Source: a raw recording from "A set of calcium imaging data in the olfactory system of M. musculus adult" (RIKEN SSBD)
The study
The authors use two-photon GCaMP imaging in living adult mice to record sensory neurons, their axon terminals in olfactory bulb glomeruli, and mitral/tufted (M/T) cells, comparing activity during nasal airflow (natural breathing, artificial sniffing or continuous flow) and during odors at several dilutions.

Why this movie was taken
It is one of a series of short scans of the dorsal bulb in an anesthetized mouse, showing M/T cell dendrites in glomeruli with GCaMP3 (brighter when calcium rises). No odor is listed; airflow condition, sniff times and driver line are not given. Both panels show the same 509 x 509 µm field (1.99 µm per pixel). Left: lightly smoothed fluorescence, fixed contrast. Right: dF/F, 5 µm blur; black no change, red to yellow to white increases, blue to cyan decreases. There are only 3 full-field frames, 0.429 s apart (0.0 to 0.9 s). The baseline is the mean of these same frames, so changes are relative to one another, not to a resting level. No motion or bleaching correction; sniffs cannot be resolved, and flicker or banding may be aliasing.

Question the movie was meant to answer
Without a listed odor, does M/T dendrite fluorescence differ between frames, and if so, where in the field?

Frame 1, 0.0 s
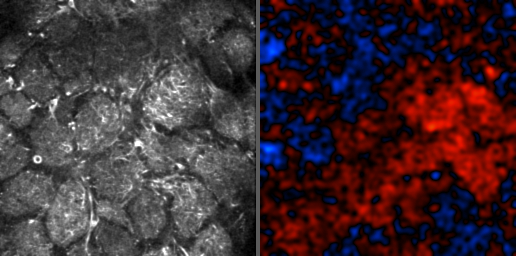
Each rounded territory here is a glomerulus, where olfactory sensory axons, typically all expressing one odorant receptor, contact the apical dendritic tufts of mitral and tufted (M/T) cells. GCaMP3 fills those tufts, giving the glomeruli their fibrous texture; the dark rims between them probably hold unlabelled periglomerular cells and glia. Thicker processes run between glomeruli, and a small ring near the field's edge is probably a cell body whose nucleus excludes the sensor.

Sensory axons release glutamate onto the tufts, depolarization admits calcium, and local interneurons restrain the response. In other work, sensory neurons also respond to the mechanical force of airflow, so breathing can drive glomeruli without odor [PMC3027679]. The movie asks whether dendritic calcium differs between moments with no listed odor.

Now, the large, brightly textured glomerulus and its neighbours beside and below it sit about 6-10% above their own three-frame average. Several glomeruli on the opposite side sit below theirs, most strongly a small one cut by the far edge of the field, at about -11%. Dendritic calcium may therefore be higher in one group, perhaps at a favourable breathing phase. Yet the increase spills across glomerular borders and most of the field is slightly raised, so neuropil signal, focal depth or a brightness offset shared by the whole field could contribute. Row-by-row sampling of one shared breath would raise whole bands, whereas this group is also bounded sideways. Resting brightness alone also reflects sensor expression, so it does not show which glomerulus is most active.

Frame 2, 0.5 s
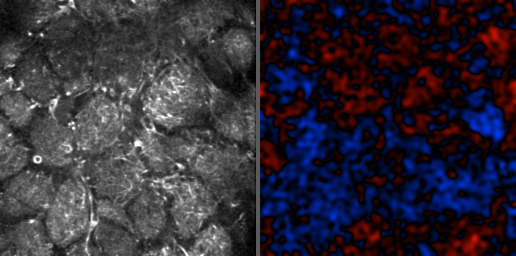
Dendritic calcium probably fell in much of the previously elevated group, while a few other glomeruli rose. The large, bright glomerulus is back near its three-frame mean, at about +2%. Its neighbour toward the field's edge has swung from about +8% to -8%, and a broad region of glomeruli below has dropped a few percent below its mean. The small glomerulus near the upper corner, one in the lower corner and one beside the ring-shaped cell are now above theirs. The largest rise is in the small glomerulus cut by the far edge, from about -11% to slightly above its mean.

Several of these patches match single glomeruli, as expected if each tuft cluster follows its own receptor-specific input. In other work, M/T cells lock to different breathing phases [PMC7378796], and calcium clearance with GCaMP3 unbinding can lower fluorescence within a few hundred milliseconds [PMC4630588]. The tuft fibres stay in place to within about 0.2 µm, so sideways tissue movement does not explain the change. The broad decrease, however, crosses glomerular borders. Other scans in this series also dim during their first second, so a scan-onset decline shared by the field could supply part of it, as could breathing-linked drive or a small focus change. Some of the drop is also arithmetic: an elevated first frame raises the mean, so it does not demonstrate inhibition.

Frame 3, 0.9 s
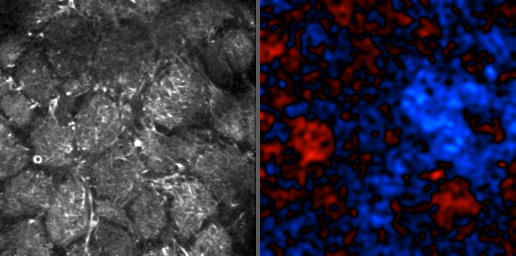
The glomeruli have diverged further, as expected if calcium in each M/T tuft group follows its own input. The large, bright glomerulus, above its mean at first and near it at 0.5 s, is now about 10% below, and the decrease continues into the glomeruli just below it. Its neighbour toward the edge has recovered to about its mean, so the two are out of step. The small glomerulus near the upper corner has reversed, from about +6% to -7%. The glomerulus next to the ring-shaped cell, with a horseshoe-shaped bright profile on its other margin, has risen from about -5% to +9%, and a bright one in the lower field from about -3% to +5%, filling much of their outlines. The small glomerulus at the far edge has kept rising, to about +9%, the reverse of the large one's course.

The field as a whole has dimmed by about 4-5% since the first frame, as other scans in this series do in their first second, so bleaching or another scan-onset decline may supply part of the falls. It cannot supply the rises or the edge neighbour's recovery. In the large glomerulus the same fibres remain in place while bright strands and the dim gaps between them fall together, which sideways movement would not produce; a small focus change is less likely but possible. Probably excitation is waning in some tufts, with calcium clearance slowed in the readout by GCaMP3, while others receive new drive, perhaps at another breathing phase. Anesthetized mice breathe at 2-4 Hz [PMC7378796], so roughly one or more breaths can pass per frame, and a fast rhythm could appear here as a slow change. Three frames cannot establish a rhythm, airflow sensitivity or inhibition.

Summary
Each glomerulus collects sensory axons that typically share one odorant receptor, and they release glutamate onto M/T apical tufts. Depolarization admits calcium, which GCaMP3 reports, while local interneurons limit the response. In other work, airflow alone can excite sensory neurons mechanically [PMC3027679]. At 0.0 s, dendritic fluorescence in the large, bright glomerulus and the neighbours beside and below it was about 6-10% above the three-frame mean, while several glomeruli on the opposite side were below, most of all a small one cut by the far edge. By about 0.5 s, the large glomerulus was near its mean or slightly above, its edge neighbour and a broad lower region had dropped, and a few peripheral glomeruli had risen. By 0.9 s, the large glomerulus and tissue just below it were below their means, as was the small upper-corner glomerulus, whereas the glomerulus next to the ring-shaped cell, a bright lower one and the far-edge one were above. Probably calcium was falling in some tufts as others gained drive. A field-wide dimming of about 4-5%, also seen at the start of other scans in this series, accounts for part of the falls.

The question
Yes for fluorescence, but not for its cause. M/T dendrite fluorescence differs between frames, and the changes in the main glomeruli are several times larger than the measurement noise. The clearest contrast is 0.0 versus 0.9 s: the large, bright glomerulus goes from about +8% to -10% and its lower neighbours also go from above to below their means, while the far-edge glomerulus (about -11% to +9%), the one next to the ring-shaped cell and the bright lower one do the reverse. At 0.5 s, the edge neighbour is low and small glomeruli near two corners are high. Glomerulus-shaped patches, with fibres fixed to within about 0.2 µm, favour local calcium changes over sideways movement or uniform dimming. However, each deviation is forced to balance across only three frames, so opposite signs over time are inevitable, and a focus shift cannot be fully excluded. Two of three faster scans in this series carry a rhythm near 2.8 Hz, probably breathing and within the 2-4 Hz range of anesthetized mice [PMC7378796]; at that rate each 0.43 s frame would span more than one breath. The movie cannot link these differences to airflow, breathing phase or inhibition.

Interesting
First, the glomerulus next to the ring-shaped cell and the distant bright lower one share a sequence: below their means at 0.0 and 0.5 s, above at 0.9 s. If rows are scanned in order down the field, they are sampled about 0.1 s apart, nearly a third of a 2.8 Hz breath, so a shared sequence need not mean a shared phase. Confidence in a link is low; faster scans with recorded respiration and many cycles would test it.

Second, the large glomerulus and its edge neighbour begin high together, then separate: the neighbour falls first (to about -8%) and recovers as the large one declines (to about -10%). They lie side by side and are scanned within about 0.05 s of each other, so neither uniform dimming nor row timing readily explains the split. Receptor-specific drive or lateral inhibition could do this. Confidence is moderate that the difference is real, low for its cause; imaging axon terminals and tufts together, then blocking GABA receptors, would separate input from local circuitry.

Third, one ring-shaped cell keeps a dark centre throughout, suggesting nuclear exclusion, whereas GCaMP filling the nucleus is linked to cell damage [PMC5904127]. It is about 16 µm across including blur, and it changes little while the adjacent glomerulus rises. Its size and place among glomeruli suit an external tufted cell (10-15 µm) better than a periglomerular cell (5-10 µm) [PMC4153298]. The second, horseshoe-shaped profile at the glomerular margin is open on one side and could be a cell body or a looping dendrite. Confidence is high that the closed ring is a cell body, low to moderate for type; marker staining and tracing its dendrites would identify it.

